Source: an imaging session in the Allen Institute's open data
# One picture, two hundred times: the upper layers of visual cortex in a mouse that could not wait

This mouse was supposed to lick when a flashing picture changed, but it licked early every few seconds. Each early lick postponed the change, so a single picture could repeat as many as 218 times in a row. Its impatience turned a training session into a long test of what primary visual cortex does when nothing new happens.

The cortex did not settle. Its best-driven neurons went on fading for half a minute while suppressed neurons recovered, leaving total activity nearly level. Seven of the eight pictures were followed by a deep trough of activity and, in the resting mouse, a rebound. And every couple of minutes, with the picture unchanged, activity jumped from one set of neurons to another, almost as far as it moved for a real change of picture.

## The circuit and the experiment

Primary visual cortex receives signals from the eye through the thalamus, mainly in layer 4. Layers 2 and 3 lie above and pass the result to other cortical areas. Layer 1, at the surface, holds long-range axons, dendrites and a scattering of neurons, nearly all inhibitory.

In this four-month-old male, excitatory and inhibitory neurons alike made a fast calcium indicator, jGCaMP8s, tethered in the cell body. Eight planes, from 36 to 320 µm deep in one column 400 µm wide, yielded 1,661 neurons over an hour. Forty lay in layer 1 and the rest spanned layers 2 and 3, perhaps reaching layer 4. Activity is given as percentage change in fluorescence (ΔF/F). Screen light reached the detector, for some pictures almost as strongly as the mean response; it confirmed the stimulus timing to about 10 ms and was subtracted.

One of eight natural pictures appeared for 250 ms, followed by 500 ms of grey, and a lick just after a change earned water. The mouse, still in training, caught 80 of 90 test changes. But it also licked at 42% of unchanged flashes that followed a pause in its licking, and it cut short 998 of 1,106 trials. The picture changed only 95 times in 4,799 flashes, and the median stretch of one picture lasted 37 flashes. The mouse walked (above 2 cm/s, typically 4 cm/s) during 23% of flashes.

As expected, the neurons told the pictures apart. Their joint activity identified the picture on 97% of single flashes, and a change doubled their mean response, from 3.5% to 6.9%.

## An unchanged picture can switch to different neurons

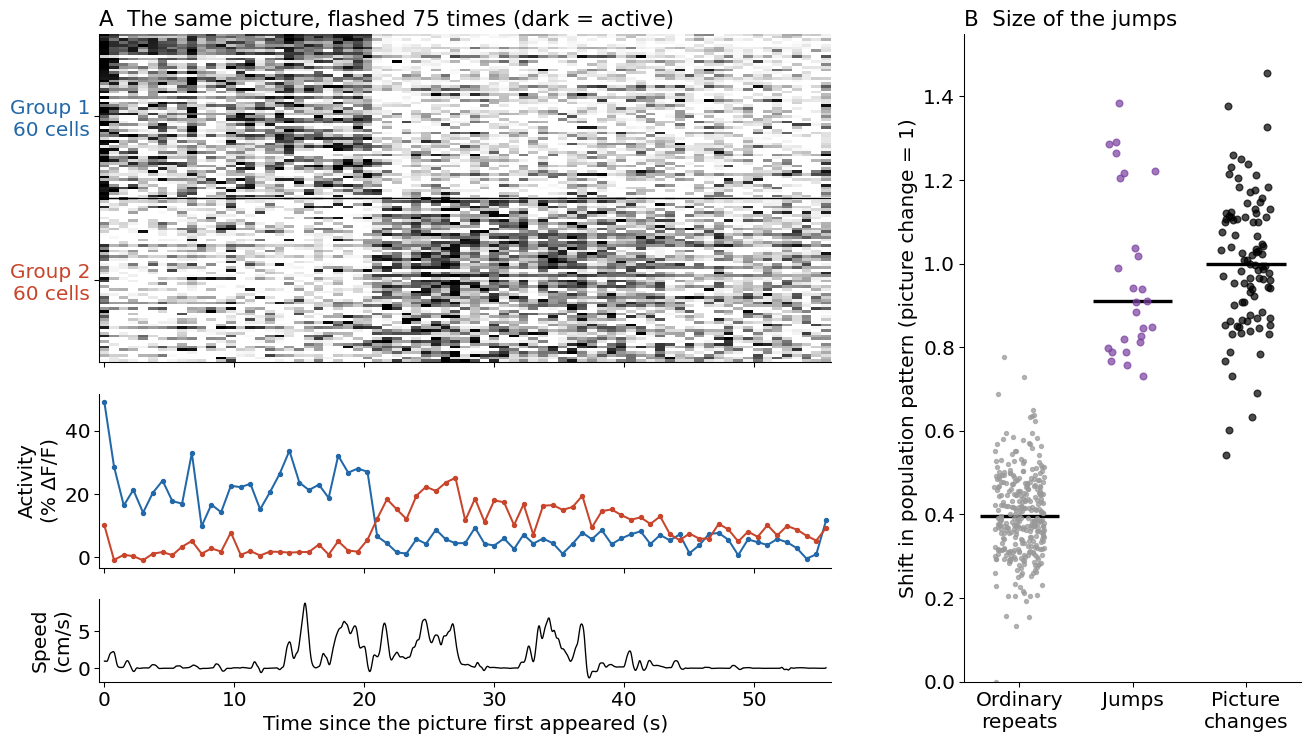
Panel A follows one of the clearest cases: two intermingled groups of 60 neurons, chosen for their behaviour at least 12 minutes earlier. For 28 flashes the first group answered the picture and the second stayed quiet. Then, within about a second, they traded places. The first fell from 23% to 5%, and the second rose from 3% to 16%.

Such jumps were the upper end of a continuous range of shifts. Of the 26 largest in 44 minutes of steady repetition, at least ten were too large to arise when flash order was shuffled, however size was measured. Separate sets of imaging planes registered the same events. The median of the 26 moved the activity pattern 91% as far as a real picture change did, against 40% for ordinary fluctuation (panel B). Jumps lacked most of a change's surge, however, raising mean activity by 1.2 percentage points against 3.7. In 14 of the 20 that could be followed, at least half of the shift remained ten seconds later. The picture usually stayed recognisable, being identified correctly on 85% of flashes just after a jump.

Two of the eight pictures accounted for 16 jumps. Jumps under the same picture, in separate stretches, involved overlapping neurons moving in one direction or the reverse (median size of correlation 0.33). Jumps under different pictures had almost nothing in common (0.06). That argues against a slip of focus or a general change in arousal, either of which should affect the same cells whatever the picture. Still, 22 of the 26 came while the mouse was moving, against 40% expected by chance.

My best guess is that the eyes moved. Head-fixed mice are known to make horizontal eye movements averaging about 7 degrees (eNeuro 2023, PMC10506534). Such a step would slide new edges onto each neuron's receptive field, and its effect would depend on the picture. No eye record was available, so a switch arising within the brain remains possible.

The mouse showed no sign of mistaking these jumps for changes. It licked on 6 of the 26, where its usual habits predicted 5.5. This test is weak, because most jumps came just after a lick, when another was unlikely.

## Each flash sets off a sequence, a trough and a rebound

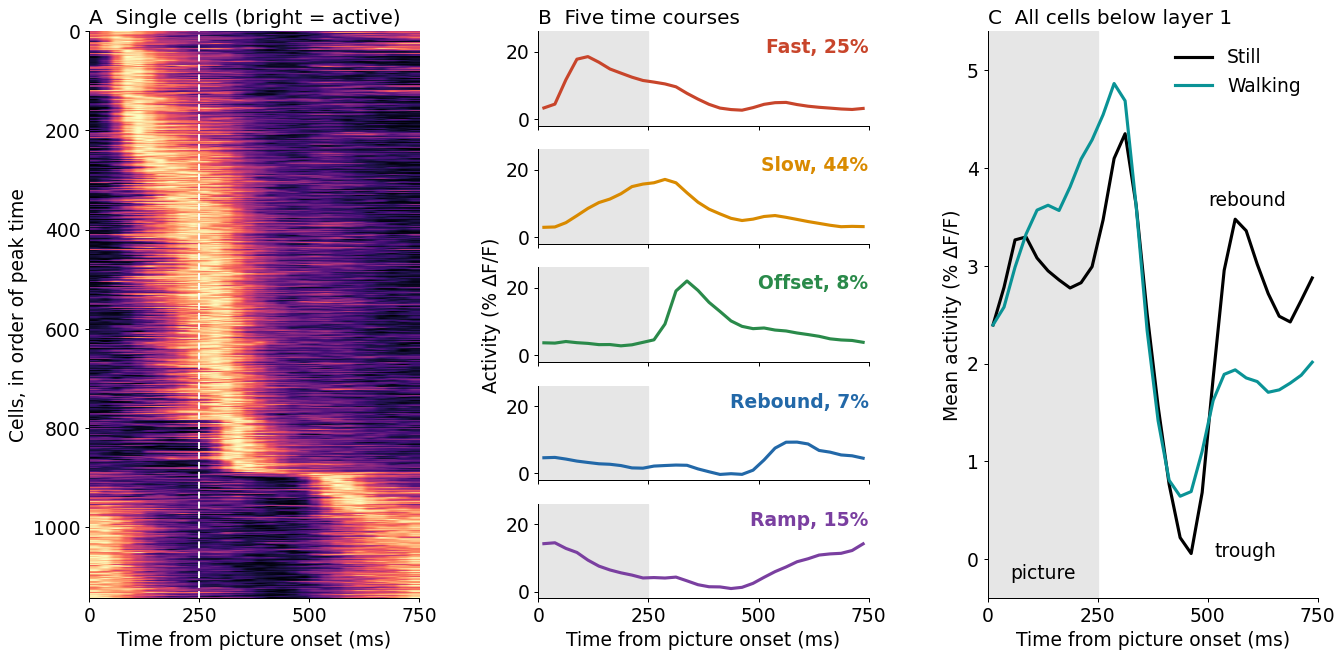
**Neurons take turns through the cycle.** In 1,143 neurons the time course for the most effective picture repeated well across separate stretches, with peak times typically agreeing to 25 ms. Panels A and B sort the cells on one half of the stretches and show the other half. The five groups are convenient divisions of a partly continuous range.

Fast cells (25%) rose at about 50 ms and peaked near 100 ms. Slow cells (44%) built up throughout the picture and peaked just after it ended, perhaps partly because calcium accumulates during steady firing. Offset cells (8%) ignored the picture's arrival and peaked about 90 ms after it vanished. Rebound cells (7%) waited until about 570 ms, well into the grey. Ramp cells (15%) climbed through the late grey and were shut down by the next picture. Nearly a third of these neurons were thus most active in response to a picture's ending or absence.

Timing belonged only partly to the cell. Among 781 neurons with a reliable response to a second picture, 52% kept their group. Chance would give 27%, and retesting with the same picture gave 86%. A neuron's place in the sequence probably depends on the balance of excitation and inhibition that each picture delivers to it.

Ramp cells look as though they anticipate the next flash. Inhibitory neurons of the VIP class are known to ramp this way between familiar pictures (eLife 2020, PMC7043888), though 15% is too many to be VIP cells alone. Release from suppression may be explanation enough. These cells were more active on a prolonged blank screen than during the task (7.5% against 4.1%), although their peak of 14% overshot the blank level.

**The whole column dips, then rebounds.** About 200 ms after the picture vanished, mean activity fell to 0.5%, far below the roughly 3% seen on a blank screen. The trough came within about 25 ms of the same moment for all eight pictures, although after one of them activity fell only to 2.0%. It appeared at every depth. Even with the surrounding glow of the tissue fully subtracted, 86% of neurons dropped below their own average.

What followed depended on the animal's state (panel C). In the still mouse, activity sprang back by 2.7 percentage points, peaking near 560 ms. During walking it recovered by only 1.0, from a somewhat shallower trough. The rise was larger at rest in all 47 stretches that contained both states. It was no replay of the picture, since its pattern across cells barely resembled the onset response (correlation 0.13).

Familiar stimuli are known to evoke oscillations near 5 Hz in mouse visual cortex (Journal of Neuroscience 2021, PMC8018737). Here the rebound followed the offset peak by about 250 ms, which would fit one cycle of a similar rhythm. The picture's disappearance may recruit a wave of inhibition, in cortex or thalamus, from which cells then escape together. The next flash always arrived too soon to show whether the ringing would continue.

## Repetition and impatience

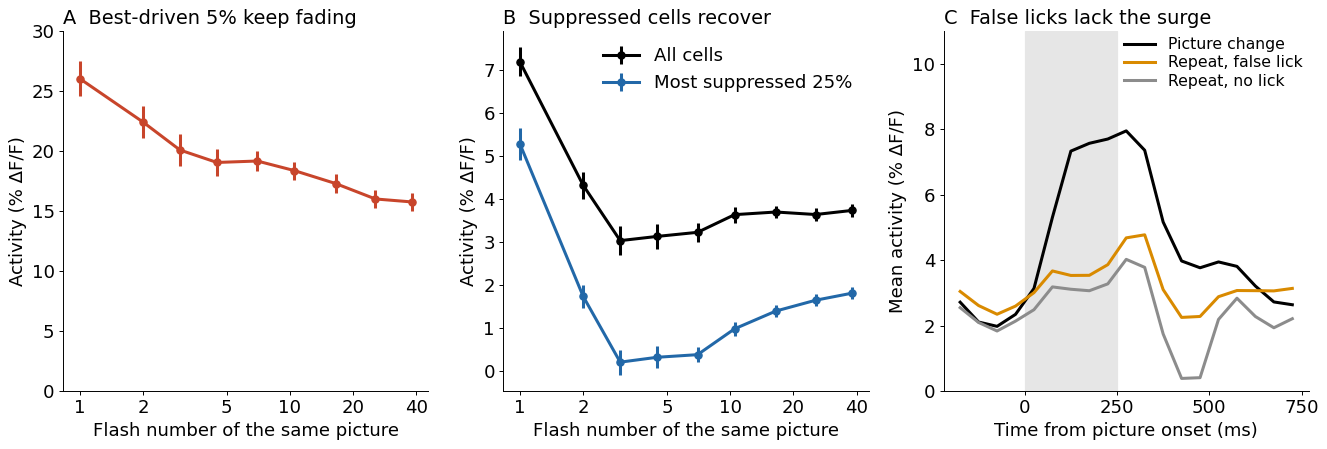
**Slow adaptation redistributes activity.** Thirty-eight stretches lasted at least 45 flashes. In these, the mean response fell from 7.2% on the first flash to 3.0% on the third, a period that usually included licking and reward, and then changed little. From the average alone, adaptation would seem to be over in two seconds.

Individual neurons kept changing. Between flashes 5–10 and flashes 31–45, the 5% of cells best driven by the picture fell from 19.1% to 15.8%, declining in 34 of the 38 stretches (panel A). The quarter of cells most suppressed by that picture rose from 0.6% to 1.8%, recovering in 31 of 38 (panel B). The population mean went from 3.4% to 3.7%, which was not a reliable difference. Both groups were chosen from other stretches of the same picture, and the recovery ranged from 0.6 to 1.3 points depending on whether late or early flashes guided the choice. Both trends survived allowance for walking and licking, and both held in stretches without jumps. The same cells changed little under other pictures, so the trends were not simply an aftermath of reward.

One plausible mechanism is that the strongly driven cells hold the others down through shared inhibitory neurons, and lose their grip as their own input weakens. Other work has found depressing and sensitising neurons side by side in this cortex, controlled by different inhibitory cell types (Nature Communications 2022, PMC8873261). In this column the two trends roughly cancelled, so a stale picture was represented by about as much activity as before, spread more evenly.

**False licks did not follow a false change signal.** Mistaken licks clustered 300–450 ms after a flash, just as correct ones did. One might suspect that the cortex had reported a change that never happened. It mostly had not (panel C).

Between 40 and 200 ms after onset, before most licks reached the spout, a real change added 3.3 percentage points to mean activity. The 656 repeats that drew a false lick added only 0.5, and carried just 9% of the pattern typical of a change; their shallower trough came later, with the lick itself. The early activity separated real changes from false licks with a score of 0.95, where 0.5 is chance and 1 is perfect. It separated false licks from withheld licks at only 0.63. Conversely, nine changes that drew no lick still evoked 79% of the change pattern.

The small excess before a false lick was already present, at the same size, before the picture appeared. It therefore looks like readiness or movement preparation reaching visual cortex from elsewhere. This column had the information to do better than the mouse did, and the errors probably arose in circuits that decide when to act.

## Depth changes what a neuron listens to

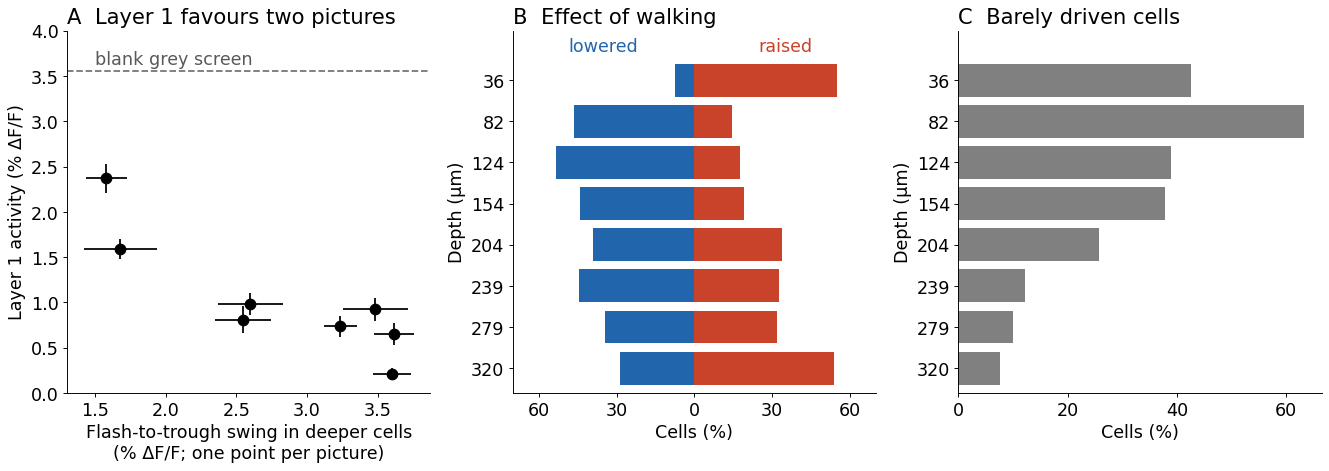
**Layer 1 is most active when the layers below swing least.** Of the 40 layer 1 neurons, 29 distinguished among the pictures, and 26 of those favoured one of the same two. Only 32% of selective neurons deeper down favoured that pair. These were the two pictures that produced the smallest swing from flash to trough in the layers below (panel A; correlation −0.88 across eight pictures, resting mainly on these two).

They were not simply weak pictures. The runner-up did evoke the smallest response in deeper cells. But the favourite, preferred by about two thirds of the selective layer 1 cells, evoked an ordinary one (3.9%, in a range of 2.4–4.4%). It was the picture that left only a shallow trough.

Layer 1 activity averaged 2.4% and 1.6% under those two pictures and 0.2–1.0% under the other six. It was higher still, 3.5%, on the blank screen before and after the task, though that amounted to only 36 seconds. The preference persisted through the grey gaps between flashes, which excludes stray screen light, and it held when the mouse stood still. Yet a change to any picture excited these cells. Their mean response tripled, and with the tissue's glow subtracted 21 of the 40 responded individually, compared with 26% of deeper neurons.

A preprint reports that layer 1 neurogliaform cells, a slow-acting inhibitory type, prefer low contrast and are inhibited by somatostatin neurons (Research Square 2024, PMC11247929). That suggests a guess: most repeated pictures recruit somatostatin cells, which both deepen the trough and hold layer 1 down, and the favoured pictures recruit them less. Neither cell types nor local picture contrast were measured here. The favourite picture also left deeper cells with their highest average activity, so layer 1 might partly follow sustained activity below.

**Walking quiets the top of layer 2/3 and excites the deepest cells.** Across the column, walking raised activity in 29% of neurons and lowered it in 42%. Each cell's tendency was stable between the two halves of the hour (correlation 0.92). The balance turned with depth (panel B). At 82–154 µm, 48% of cells were lowered and 18% raised. At 320 µm, 29% were lowered and 54% raised.

Suppression fell mainly on the grey intervals and on cells that the current picture did not drive. In the upper planes the best-driven cells gained about 4 percentage points on a resting response of 14%, while their neighbours lost slightly. Walking therefore made the picture stand out more against background activity. Stronger visual drive combined with stronger broad inhibition would do this. Locomotion is known to excite several classes of inhibitory neuron during visual stimulation (eLife 2016, PMC5030095).

Some of the suppression may be optical, because the superficial tissue dimmed during walking, perhaps through blood flow. The fractions above have that glow subtracted. Activity inferred from brief calcium transients also fell in the upper planes, though only by 4–23% in total, because gains in a few cells offset losses in many. Layer 1 cells were mostly raised, but that result depended on how the glow was subtracted.

**Weakly driven neurons sit near the surface.** With thousands of flashes even faint responses become detectable, and only about 4% of neurons showed no reliable response to flashes, picture identity or changes. But in 28% of neurons the pictures explained less than 1% of the variation in the signal, much of which is measurement noise. In only 13% did they explain more than a tenth.

The barely driven cells made up 63% of neurons at 82 µm and only 8% at 320 µm (panel C). They tended to be dim, but the gradient remained after allowing for noise, and among cells of similar brightness (58% against 4%). Most were demonstrably active: three quarters produced at least five large calcium transients. Walking lowered 48% of them and raised only 14%.

Responsiveness to gratings is also known to increase with depth (eNeuro 2020, PMC7092962). The uppermost cells may receive less drive from layer 4, or they may need features that eight pictures failed to supply. Blur from neighbouring cells grows with depth and could exaggerate the gradient.

## What this column suggests

These results come from one column in one mouse on one day, and they cannot show what training changed. Within that limit, the upper layers treated a repeated picture as a continuing event. Which neurons carried it depended on the time since the flash, the number of repeats, whether the mouse was walking and, perhaps, where its eyes pointed. The picture stayed identifiable through nearly all of this. But a downstream circuit that simply watched these cells for a large shift in pattern would be fooled every couple of minutes. If the jumps are eye movements, detecting a change in the world may require the brain to discount the changes it makes itself.

